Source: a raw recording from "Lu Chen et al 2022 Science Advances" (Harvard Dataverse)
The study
Six head-fixed mice were imaged with a miniscope and a behaviour camera during air, heat or von Frey filament stimuli to the face, with full or no whiskers; 18 other sessions used fibre photometry. The authors' code scores stimuli, whisking and wiping.

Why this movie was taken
It is one of six sessions from mouse c2h6, here awake on a wheel, whiskers trimmed off, with noxious radiant heat (halogen lamp, 4-5 s) to the whisker pad every 20-30 s. Synapsin-GCaMP6f reports calcium in layer 2/3 around the C2 barrel (one-photon). Large left: smoothed local dF/F, broad background subtracted; black = each pixel's 30th percentile, white = +4.9%. Vessel outlines there can come from motion or blood volume. Top right: raw fluorescence, half size. Bottom right: mouse camera, log contrast, nearly dark with the lamp off. Lamp on: frames 21-46 (121.5-126.5 s) and 120-145 (141.4-146.5 s). The excerpt has 160 frames of 0.2 s (means of 4 at 20 Hz), 117.5-149.5 s of 26 min, not chosen for content. Brain panels are rigidly motion-corrected. Whisk cycles are not resolved, sub-second camera-brain lags are unreliable, and pixel size is unknown.

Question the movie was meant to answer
Does calcium activity in this field, or the mouse's visible behaviour, change around the heat periods, and if so where and when?

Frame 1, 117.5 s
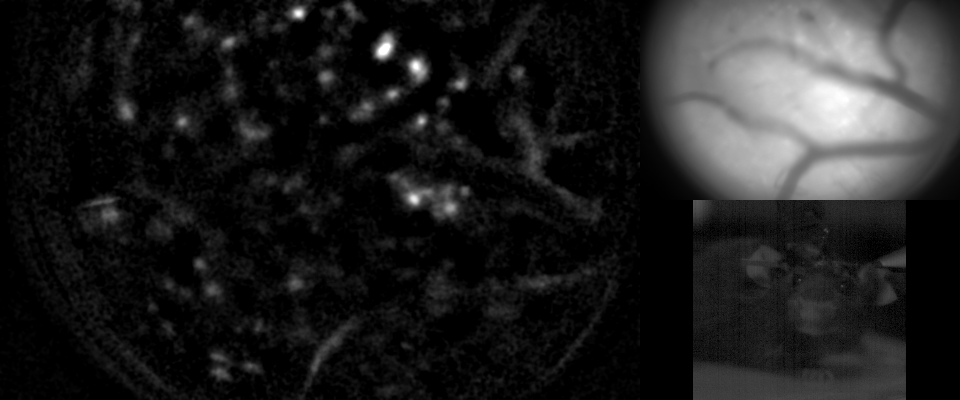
Layer 2/3 of the barrel cortex is ticking over with sparse ongoing activity before any heat arrives in this excerpt. Normally, whisker follicle afferents in the trigeminal nerve signal through the brainstem and thalamus to this map, where strong inhibition lets few layer 2/3 neurons fire at once. Movement and arousal also modulate these cells. With the whiskers trimmed, input from whisker contact should be much reduced, though the follicles and the muscles that move them remain. Noxious heat instead recruits thermosensitive trigeminal nociceptors in the skin, and the experiment asks whether that input, or the behaviour it provokes, changes cortical firing.

At 117.5 s the lamp is off. GCaMP6f reports raised calcium in scattered compact spots, probably individual neurons or small groups blurred by one-photon scatter. The strongest are a pair beside one large surface vessel and a cluster between that vessel and the next, while most of the field stays near its baseline. Because the indicator outlasts the spikes that load it, these cells may have fired up to about a second earlier. The faint branching streaks follow vessels and probably do not report neuronal firing. The mouse faces the camera, with a forepaw probably resting on the wheel; one dim frame cannot show whether it is moving.

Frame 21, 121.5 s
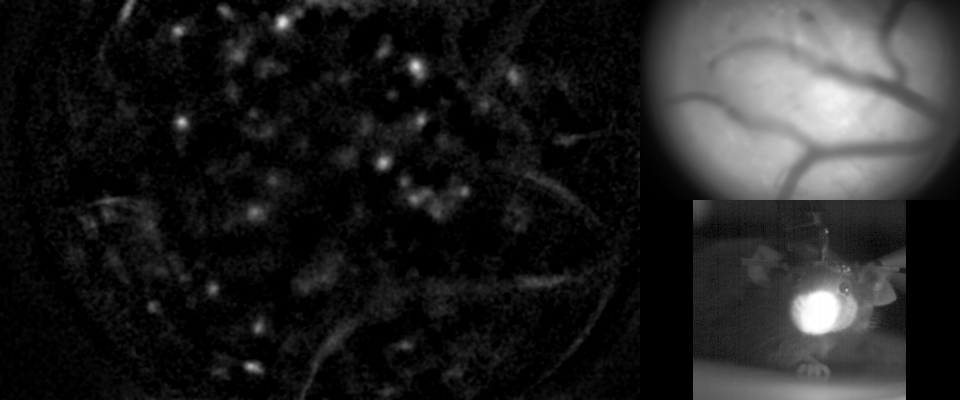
Layer 2/3 keeps up its sparse activity, but the active set changes before heat can account for it. One of the bright pair beside the vessel fades over about 3 s; its partner falls to about half and is bright again by 120.9 s. The cluster between the vessels dims, while a compact spot next to it is bright by 120.9 s. GCaMP6f decays over hundreds of milliseconds, so the slow fade probably reflects tapering firing, and the new spot other cells becoming active.

The mouse starts a stepping bout in the dark. Its forepaw stays planted until 118.1 s, leaves its place at 118.3 s, and the limbs then keep changing position until about 121.1 s; one ear changes shape by 118.7 s. Bright sources do not increase overall (about 13 before, 8-14 during), so this bout exchanges active cells rather than adding to them. Vessel outlines strengthen to 119.5 s and mostly fade by 120.9 s, probably through brain motion or blood volume.

At 121.5 s the lamp lights the snout. The visible eye is open and the forepaw is planted again, with no wipe yet. The skin has probably barely warmed, so this is essentially a pre-response baseline, though one that follows stepping.

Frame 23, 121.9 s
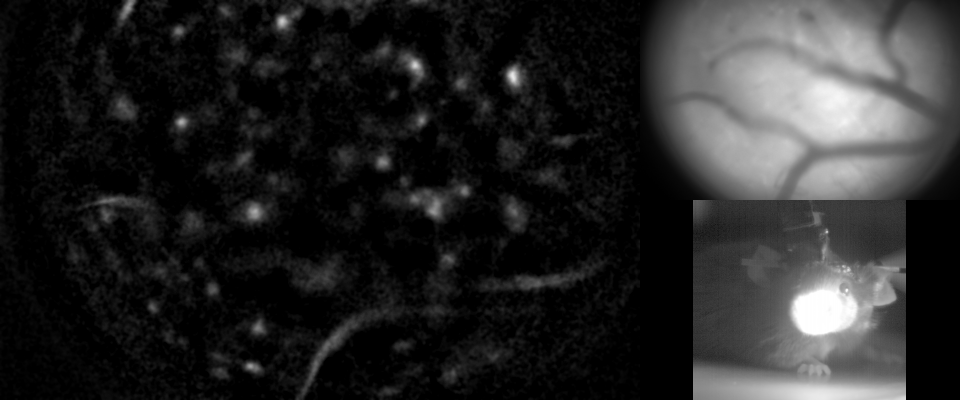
Layer 2/3 shows local turnover, not a field-wide response, in the first 0.4 s of lamp light. The clearest gain is a compact spot beside the short vessel branch that joins the upper large vessel. It was already faintly raised at 121.5 s and brightens through 121.7 to 121.9 s, so a neuron or small group there is probably firing. Weaker patches rise near the tip of the upper vessel and just below that vessel, while several other bright spots hold or dim.

This is probably too early for noxious skin heating, because the lamp is still brightening. Spontaneous firing, arousal or the light itself could explain the gain as well. The lower vessel's outline strengthens by 121.7 s; a blood-flow response to heat would normally take longer, so slight brain motion is more likely.

The mouse keeps its eye open and its forepaw on the wheel. It shows no wipe or clear withdrawal.

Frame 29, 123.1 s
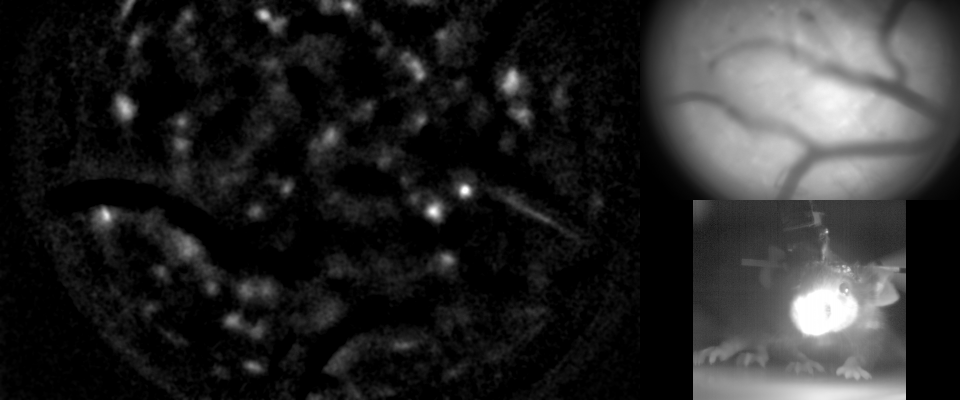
The mouse breaks into stepping again, and layer 2/3 begins to recruit more cells than it loses. The forepaw is still on the wheel until 122.1 s, then shifts by 122.3 s; from 122.5 s the paws appear at several places within single 0.2 s averages, implying rapid movement. No paw wipes the face. Warming skin could be driving escape-like running about 0.8 s into lamp light, but startle at the light or spontaneous running are also possible, and the mouse was stepping a second or two before the lamp without any heat.

In the cortex, a cell or small group near the tip of the upper vessel brightens steadily, two compact spots between the large vessels strengthen, and several below the lower vessel rise after 122.5 s. A few others fade, but bright sources grow from about 12 to 19 by 123.1 s. In other work running alone raises layer 2/3 activity in barrel cortex without touch (PMC6565743), so locomotion competes with nociceptor input as the cause.

Part of the lower vessel darkens from 122.7 s with a bright lower edge, and its apparent width grows by a few percent. Slight brain motion, blood volume or rising neuropil around the vessel could contribute, and all make gains beside it less certain.

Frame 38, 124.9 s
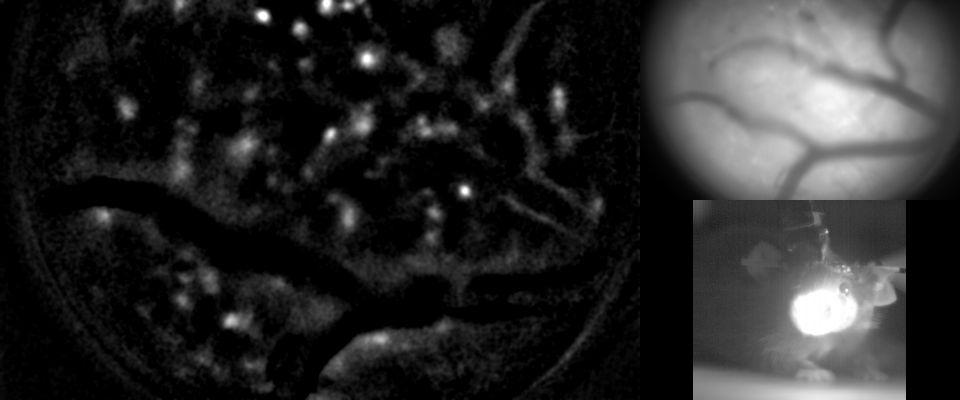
Layer 2/3 holds a broad, raised level of activity 3.4 s into lamp light, while the mouse keeps running. Bright sources number 21-23 from 123.7 s, about twice the level at lamp onset, even as individual cells swap places. The forepaws change place or blur from frame to frame, the visible eye stays open and no paw reaches the face. The skin could now be hot enough to drive nociceptors, but movement and heat overlap, so their effects cannot be separated.

A neuron or small group far above the upper vessel switches on from 123.3 s and is near its maximum by 124.3 s. The one beside the short vessel branch peaks near 123.5 s and fades, as a neighbour farther from the branch peaks near 124.3 s. From then, a compact spot above the upper vessel and a cluster along it brighten. Of the pair between the large vessels, one fades and one holds, probably through sustained firing.

The dark band now covers the lower vessel and its branches. The vessel looks 5-8% wider than just before the run while its centre hardly moves, which weakens my earlier preference for motion. Arterial dilation, which accompanies running in somatosensory cortex (PMC7556878), or neuropil brightening around the vessel fits better, though this vessel's type is unknown and a focus shift could add to the change.

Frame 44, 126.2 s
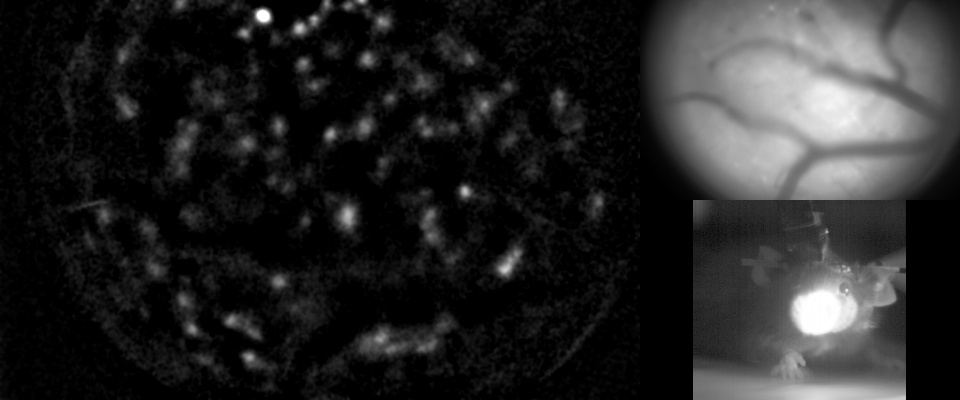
Layer 2/3 stays broadly recruited to the end of the light period, although cells keep exchanging and the signal has begun to weaken. Bright sources still number 21-26, about twice the pre-lamp level, while the bright area has fallen by roughly a third since 125.1 s. Heat is therefore accompanied by a sustained population rise in this trial, but running accompanies it too.

From about 125.3 s the dark band over the lower vessel and its bright flanks fade together, the apparent width shrinks back, and little remains by 126.2 s. Dilation usually outlasts movement, so so quick a recovery during continued stepping weakens my dilation reading. Falling neuropil calcium would explain both changes, because subtracting a raised broad background darkens vessels; motion or blood volume could still contribute.

Between the large vessels, a neuron or small group brightens at 125.1 s and fades over the next second, consistent with a brief burst and GCaMP6f decay. Another, beside the lower vessel, rises from 125.1 to 126.0 s and stays raised, suggesting continued firing. Several earlier spots dim.

The forepaws still change place; by 126.2 s one appears lifted with digits spread, below the snout, probably mid-step. No wipe is visible.

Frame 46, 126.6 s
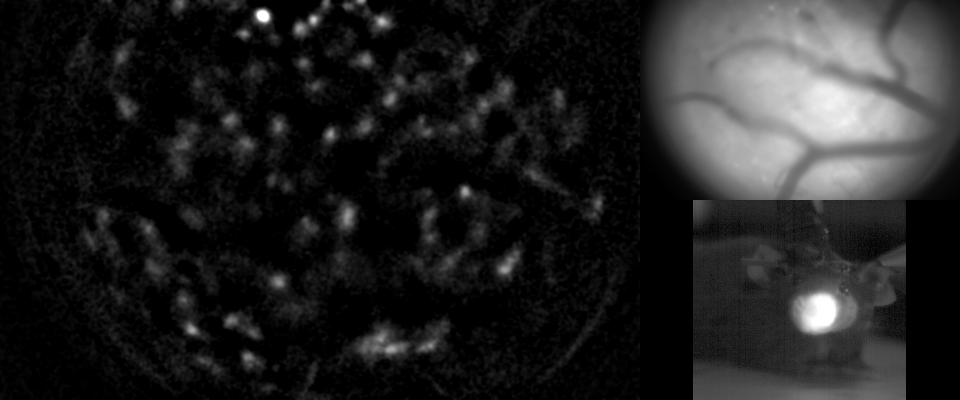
Layer 2/3 shows no synchronized change as the lamp begins to dim. Just below the upper vessel, near its tip, a compact spot strengthens through 126.4 to 126.6 s, so a neuron or small group there is probably becoming active. The strong spot between the large vessels fades over the same 0.4 s, consistent with firing tapering and GCaMP6f decaying, while the cluster below the lower vessel stays active. Edges reappear along the upper vessel and the descending branch of the lower one; slight brain motion is likelier than new firing there.

The stepping forepaw leaves its place below the snout by 126.4 s, and the limbs then become too dim to follow. The mouse therefore moves at least into the start of the dimming, with no visible wipe. The eye is harder to see by 126.6 s, so a squint cannot be judged. The skin probably remains hot, so nociceptor drive need not stop with the light.

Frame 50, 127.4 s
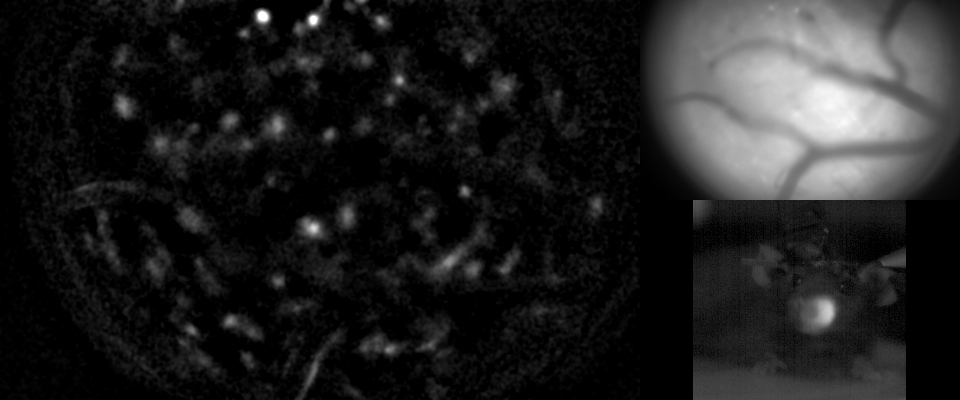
Layer 2/3 activity drops back as the lamp glow dies away, although a few cells rise against the decline. Bright sources fall from about 21 at 126.6 s to 14 at 127.4 s, close to the level before the lamp came on. Cooling skin or the loss of light could release these cells; stepping also slackens at 126.8-127.0 s, which could contribute.

Between the large vessels, a neuron or small group climbs from faint to bright by 127.0 s and goes on brightening, probably through renewed firing, while its neighbour dims. Another, far above the upper vessel, has been building since before the lamp dimmed and becomes strong by 127.4 s; one just beyond that vessel's tip recovers slightly. The cluster below the lower vessel fades, so the activity it kept at 126.6 s is now tapering.

Bright edges leave the upper vessel after 127.0 s and strengthen along the far end and descending branch of the lower one. A slight shift of the brain during movement fits this better than firing.

The mouse then picks up again: by 127.4 s one ear changes shape and a forepaw shows low on either side. No wipe is visible. The decline is gradual rather than a synchronized shutdown, and there is no shared rebound.

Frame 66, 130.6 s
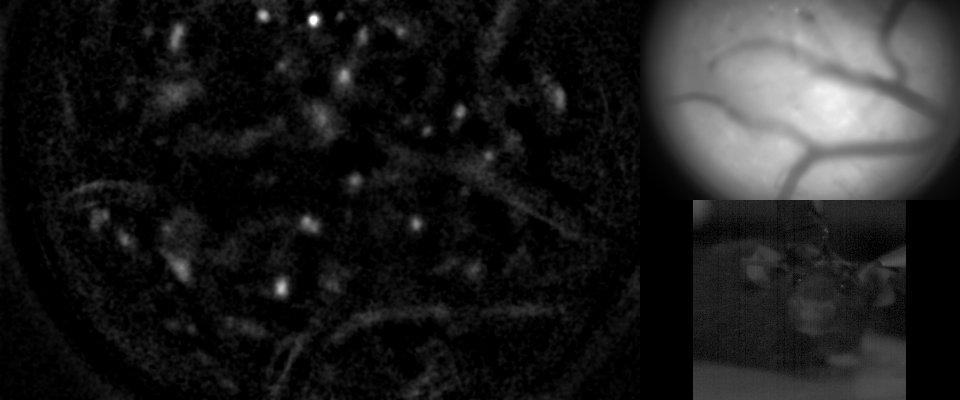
The mouse steps for another 1.5 s and then falls still, and layer 2/3 activity declines after it. Stepping continues to about 128.8 s; from about 129.0 s the trunk, ear and limbs hold their places. Brief brightening of the pale forms in front is a change in room light, not movement. No wipe is visible. Bright sources hold near 11-16 until 129.6 s and then drop to about 10 by 130.6 s, so reduced movement or arousal is a good candidate for the quietening, alongside cooling skin.

Within that decline the cells stay staggered. Between the large vessels, the strong source resolves into two touching spots by 128.0 s, probably two neurons or groups; both stay raised while dimming slowly, suggesting continued firing. A separate source there brightens by 128.4 s, holds past a second, then weakens. Two more, beside and beyond the lower vessel, rise by 129.0 s and peak near 129.6 s. Another, below the upper vessel, peaks around 130.0 s as the patch beside that vessel's tip fades.

The lower vessel's dark band returns by 128.4 s, largely clears by 129.0 s, and a bright outline is present at 130.6 s. Its return while the mouse steps and loss as it stops suggest brain movement, though neuropil or blood volume could contribute.

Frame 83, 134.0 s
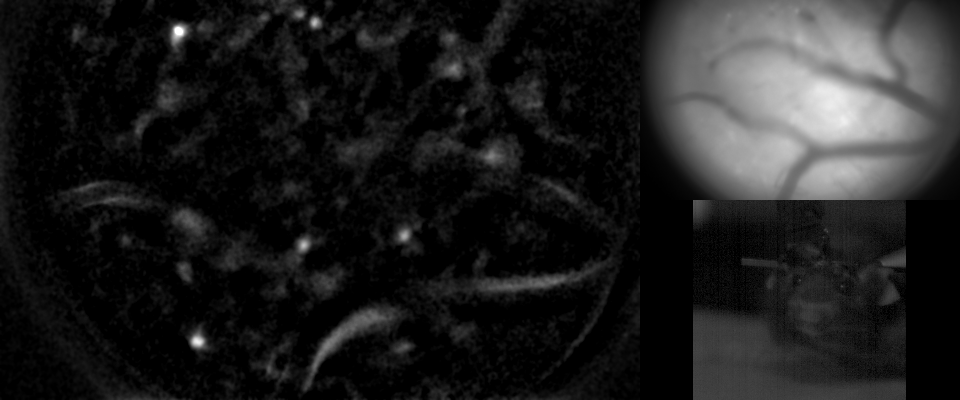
Layer 2/3 reaches its quietest stretch so far while the mouse stands still, and then the mouse makes a large postural change. Bright sources number only 5-7 from 131.4 to 134.0 s, against 11-13 before the first heat. The mouse holds still until 132.8 s, lifts a forepaw by 133.0 s, and by 133.4 s its trunk has swung round behind the fixed head, with limbs changing place and the ear on that side altered. This suggests turning with renewed stepping; no wipe is visible. The turn brings no immediate field-wide rise, so movement alone does not guarantee recruitment.

A few cells change before the swing. Between the large vessels, the touching pair fades by 131.8 s, and a separate source beside it is bright by 132.8 s. A second newcomer there peaks near 133.4 s and dims. Another cell or small group, below the lower vessel, strengthens from 132.4 s and stays bright, as does one far beyond the upper vessel's tip. Because the first rises precede the visible swing, spontaneous firing or movement preparation could drive them.

By 134.0 s one-sided crescents edge the lower vessel and its descending branch, probably from brain displacement rather than firing.

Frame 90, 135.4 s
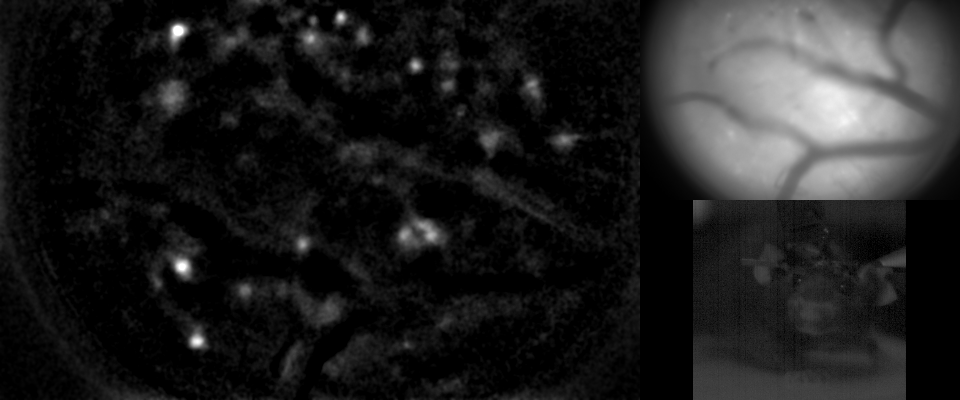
Layer 2/3 recruits several cells or small groups within about a second, 8-9 s after the lamp went off, as the mouse continues its postural change. Below the lower vessel, a faint spot turns bright between 134.2 and 134.4 s and holds, suggesting a firing burst that continues. Between the large vessels, the brief-looking newcomer stays active and neighbours beside it build from 134.8 s into a lobed cluster. Around the short branch one spot peaks near 134.8 s and fades while another persists; later gains appear above the upper vessel and at its tip.

The mouse's ear is reoriented by 134.4 s, and pale forms low in front, possibly forepaws, then change; no wipe is visible.

The vessel crescents vanish by 134.8 s, supporting brain displacement, then the lower vessel darkens by 135.2-135.4 s, as it did during running in the light. Such recruitment and darkening therefore do not require the lamp; movement or arousal is a likely driver, though spontaneous firing remains possible.

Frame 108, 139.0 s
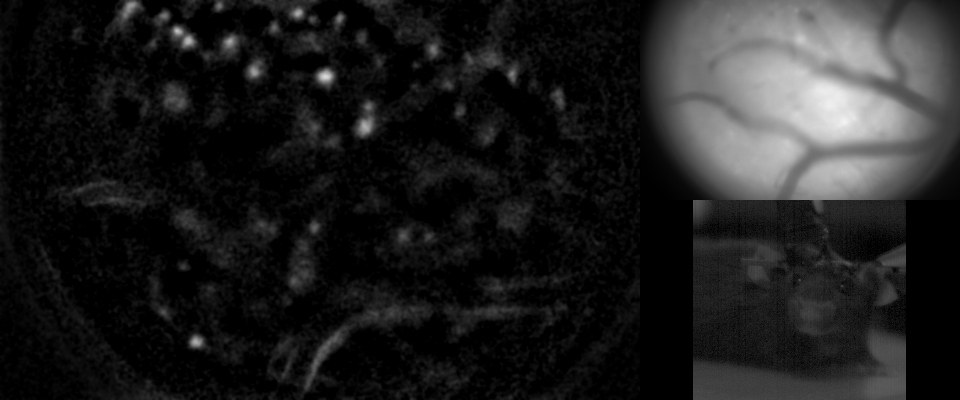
Layer 2/3 activity peaks and then subsides as the mouse stops stepping, about 12 s after the lamp went off. Bright sources reach about 17 at 135.8-136.0 s while the limbs are moving, then fall to 7-9 by 138.0-139.0 s. The mouse steps until about 138.0 s, with a change of ear shape near 137.2 s, and holds still from about 138.2 s; no wipe is visible. This rise and fall in the dark shows that recruitment can follow movement without heat, though it stays below the level reached during the first heat.

The lobed cluster between the large vessels dims unevenly over 3.6 s to two faint spots, much slower than GCaMP6f decay alone, so firing there probably tapers. Below the lower vessel one cell or small group fades by 137.8 s, while the one farther below stays active longer. Above the upper vessel, a source peaks near 136.6 s and then weakens. Another beside that vessel emerges from 137.8 s, and one just above it is bright by 139.0 s, after the mouse has stopped; these may be spontaneous or delayed.

The lower vessel's dark band clears by 136.6 s, then bright edges build on both sides over about 2 s as its apparent width shrinks by a few percent. This slow, two-sided change fits narrowing better than displacement, though falling neuropil signal or motion could contribute.

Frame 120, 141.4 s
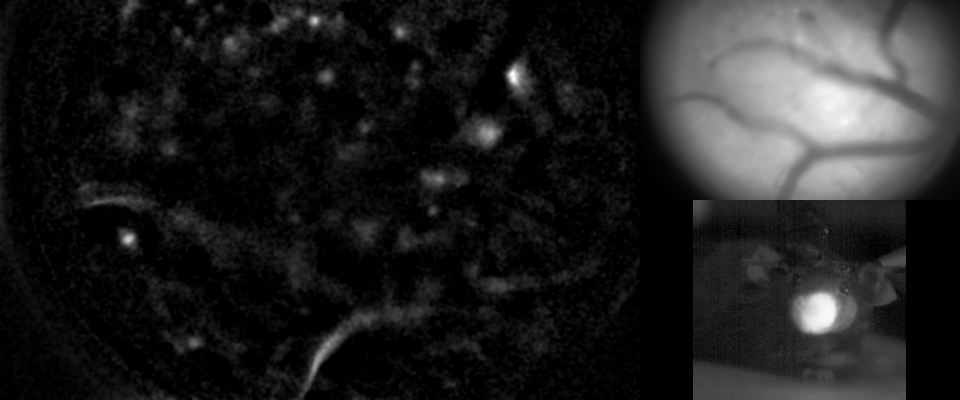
The mouse starts a new stepping bout, and layer 2/3 recruits a small new set of cells, before the second heat begins. The mouse is still until about 139.4 s. By 139.8 s one ear narrows, the trunk outline changes and paws appear low in front; the limbs keep changing place until about 141.2 s, without a visible wipe, and a forepaw is planted again as the lamp comes on.

Overall activity is low: only 5-7 sources are bright around 140.2-141.4 s, despite the stepping. About a second into the bout, sources beside the short vessel branch and below the upper vessel are clear (140.6 s). One between those two and another under the far end of the lower vessel strengthen by 141.0 s. Several cells around the upper vessel taper instead. Movement or arousal could drive this exchange; heat cannot, because the skin is first lit at 141.4 s. Activity near the short branch, also seen at the first lamp onset, therefore needs no light, though darkening of that branch may inflate its signal.

The lower vessel looks narrowest near 140.0 s, which supports narrowing; its paired edges then become largely one-sided as the brain shifts slightly during stepping, so displacement probably adds to the picture.

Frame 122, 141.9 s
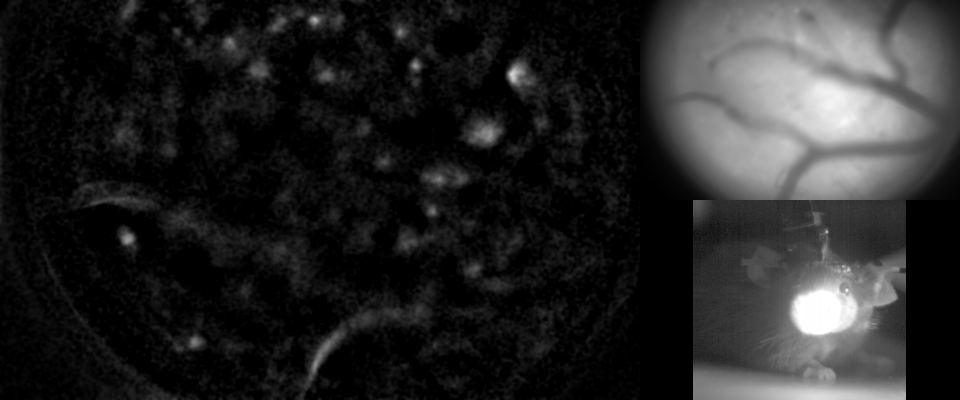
Layer 2/3 again shows only small local exchanges in the first half second of lamp light, and the mouse has paused. One forepaw keeps its place on the wheel, the visible eye is open, and there is no wipe or withdrawal. The skin is probably still short of noxious temperature, as it was at this stage of the first trial.

Above the upper vessel, a neuron or small group emerges from 141.7 s while a neighbour farther from the vessel fades, and another source nearer the short branch sharpens. A spot between the large vessels becomes clear by 141.9 s. These are modest gains, which ongoing firing, arousal or the light could explain.

The source beside the short branch holds or slightly dims, whereas a source there brightened at the first onset. That argues against a fixed lamp-onset response at this site. Edges along part of the lower vessel fade as the forepaw stays put, consistent with brain motion settling, although the descending branch keeps its crescent.

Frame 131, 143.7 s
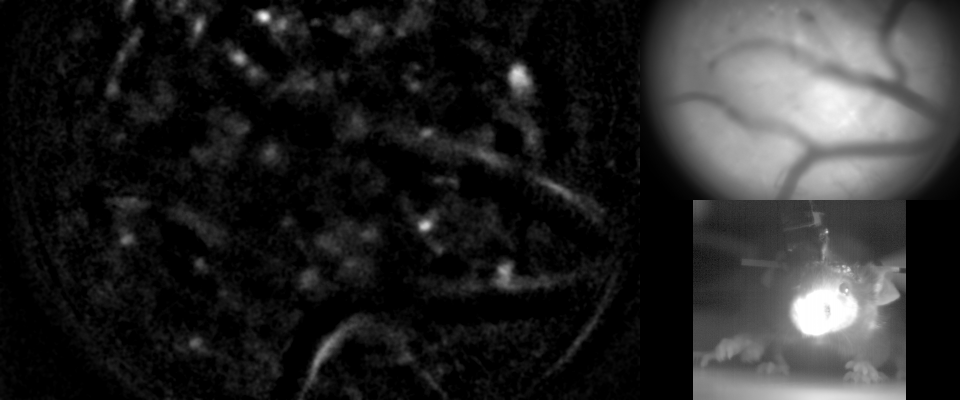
The mouse starts running about 1.3 s after lamp onset, and layer 2/3 shifts its activity without a field-wide surge yet. The forepaw holds its place to 142.5 s; at 142.7 s several paws are spread along the wheel, then change place. The ear on the far side looks reduced from 142.7 s, possibly folded back or hidden by a turn. The eye stays open and there is no wipe. Running followed lamp onset in the first trial too, so an evoked escape or startle is possible, but similar stepping bouts began in the dark at 118.3, 133.0 and 139.6 s, so two trials prove little.

The neuron or small group far above the upper vessel, which switched on during the first heat, switches on again from 143.3 s and is bright by 143.7 s. It rises about 1.8-1.9 s after the lamp in both trials. Between the large vessels, one source brightens from 142.9 s and remains active, while its neighbour fades. Another beside the lower vessel strengthens after 143.1 s. The source beside the short branch persists, whereas two near the upper vessel fade.

Darkening along the upper vessel and diffuse gains near the lower one are present by 142.5 s, before visible stepping; arousal, blood volume or bracing could contribute. By 143.7 s, edges along vessels and the field rim point to brain displacement.

